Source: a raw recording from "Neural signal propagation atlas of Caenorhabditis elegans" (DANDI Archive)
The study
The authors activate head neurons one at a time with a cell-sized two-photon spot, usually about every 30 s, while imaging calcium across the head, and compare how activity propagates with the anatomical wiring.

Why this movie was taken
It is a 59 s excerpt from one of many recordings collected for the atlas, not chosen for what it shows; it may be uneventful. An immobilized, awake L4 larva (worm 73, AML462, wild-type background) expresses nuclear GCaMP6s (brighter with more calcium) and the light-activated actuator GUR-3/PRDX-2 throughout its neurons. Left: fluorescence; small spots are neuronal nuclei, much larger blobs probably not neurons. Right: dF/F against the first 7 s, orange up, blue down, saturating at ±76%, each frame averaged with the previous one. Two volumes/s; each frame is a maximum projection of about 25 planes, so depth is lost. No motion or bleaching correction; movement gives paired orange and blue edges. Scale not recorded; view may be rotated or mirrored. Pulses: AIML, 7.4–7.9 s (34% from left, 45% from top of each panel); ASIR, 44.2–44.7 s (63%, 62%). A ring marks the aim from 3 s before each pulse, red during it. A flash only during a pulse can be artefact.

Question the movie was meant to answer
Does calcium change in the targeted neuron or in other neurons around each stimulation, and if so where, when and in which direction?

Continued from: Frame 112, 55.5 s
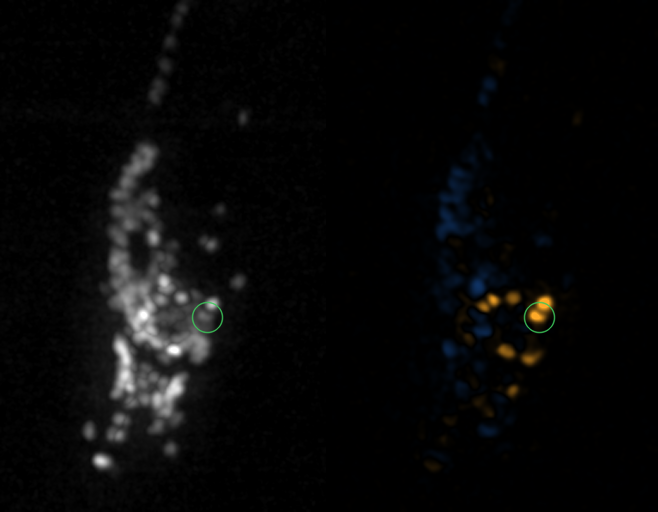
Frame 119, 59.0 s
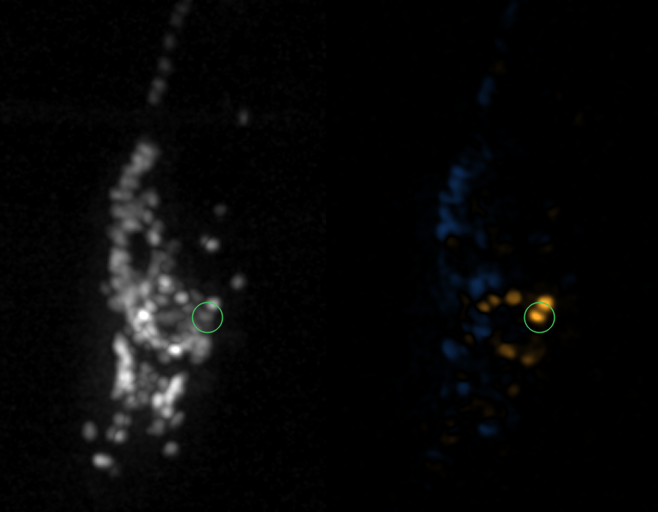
Most of the neurons recruited after ASIR's pulse are recovering, while calcium at the aim stays high more than fourteen seconds after the light. The inner nucleus still averages about three times baseline and the edge nucleus eased only slightly, so calcium entry probably continues. At the edge of the nerve-ring gap, both nuclei weaken gradually, the outer one to about half its peak rise. Toward the ventral ganglion, the innermost continued the fall it began after 53 s, the middle one has fallen since about 56 s, and the one closest to the aim eased and then brightened in the last volume. The innermost therefore does seem to have recovered first.

This uneven decline fits partners adapting or clearing calcium while ASIR stays active, but separate recovery from a shared drive would look similar. Nuclei toward the nose flicker as before. Two nuclei flanking the innermost stay about a third below their starting level, a lasting decrease that could be lower calcium or slow depth drift, not firm evidence of inhibition.

The excerpt thus ends with a delayed, sustained rise at ASIR's aim and probable recruitment nearby. AIML's case is weaker: its site rose late, and the strongest signal came from a neighbouring position.

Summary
In this larva, GUR-3/PRDX-2 lets light depolarize a chosen neuron, and nuclear GCaMP6s reports the calcium that follows, in that cell and in any cell reached through synapses, gap junctions or peptides. AIML's site flashed during its pulse (7.5 s) and fell back by 8.5 s, probably from direct excitation. Calcium rose there faintly from 11.5 s and more steeply after 13.5 s. One neuron at the aim's inner edge came to dominate, peaking near three times baseline at 22-27 s and declining in stages to near rest by 48 s; its flat top on the display was saturation. A cord-end retrovesicular neuron was raised by about 50% from 11-13 s and faded until about 44 s. Five nuclei around the nerve ring rose together from about 14 s, by 30-50%, and mostly faded.

After ASIR's pulse (44.2-44.7 s), two touching nuclei at its aim rose from 46.5 s, levelled off by 48-49 s and were still high at 59 s. From 47-50 s, three nuclei toward the ventral ganglion and two at the edge of the nerve-ring gap also brightened, then weakened. Such long signals suggest sustained calcium entry.

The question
Partly. After ASIR's pulse, calcium increased at the target with a two-second lag (46.5-48 s, lasting to 59 s). The nucleus inside the aim, silent until then, is the likelier ASIR. About five other nuclei were raised by 50-53 s. However, four of these and the edge nucleus had already risen together near 16.5 s, so much of this is probably shared or spontaneous activity. For AIML, the increase was late (11.5-25 s). It included the nucleus the spot had lit, but the largest signal lay beside it, so neither that cell's identity nor the cause is secure. Similar delayed rises follow pulses in other worms of the dataset. Decreases did occur. Retrovesicular dimming began before the first pulse and, with the typical nucleus down only about 5% by the end, exceeds bleaching. Two nuclei flanking the innermost recruited one fell by a quarter to a third after ASIR's pulse. Slow depth drift is not excluded, so neither is firm evidence of inhibition. One trial per target cannot establish causation.

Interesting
1. The ventral-ganglion neuron rose over about ten seconds and took some twenty more to recover. This could be a slow regenerative state or a graded response to lasting input; plateau potentials are known in other worm neurons such as RMD [PMC7704255]. The duration is well supported, the mechanism a guess. Identify the cell with a multicolour landmark strain, repeat pulses of varied strength with sham pulses, and test calcium-channel mutants.

2. The same set of nuclei, namely the edge nucleus at ASIR's aim, two toward the ventral ganglion and two at the gap's edge, rose about 7-9 s after AIML's pulse and again after ASIR's, more strongly. They may form a co-active group that either neuron can engage, or one that fires spontaneously. Their co-activity is well supported, since sideways movement was negligible; its cause is open. Correlate tracked neurons during long unstimulated recordings.

3. The two nuclei at ASIR's aim rose together and stayed high, while partners weakened. Yet only the edge nucleus had been active earlier, so they are not obligately coupled. They could be weakly coupled, share an input or both have caught the light. Restrict GUR-3 to ASI, target the neighbour alone, and compare innexin and *unc-31* mutants, the latter testing peptide release.

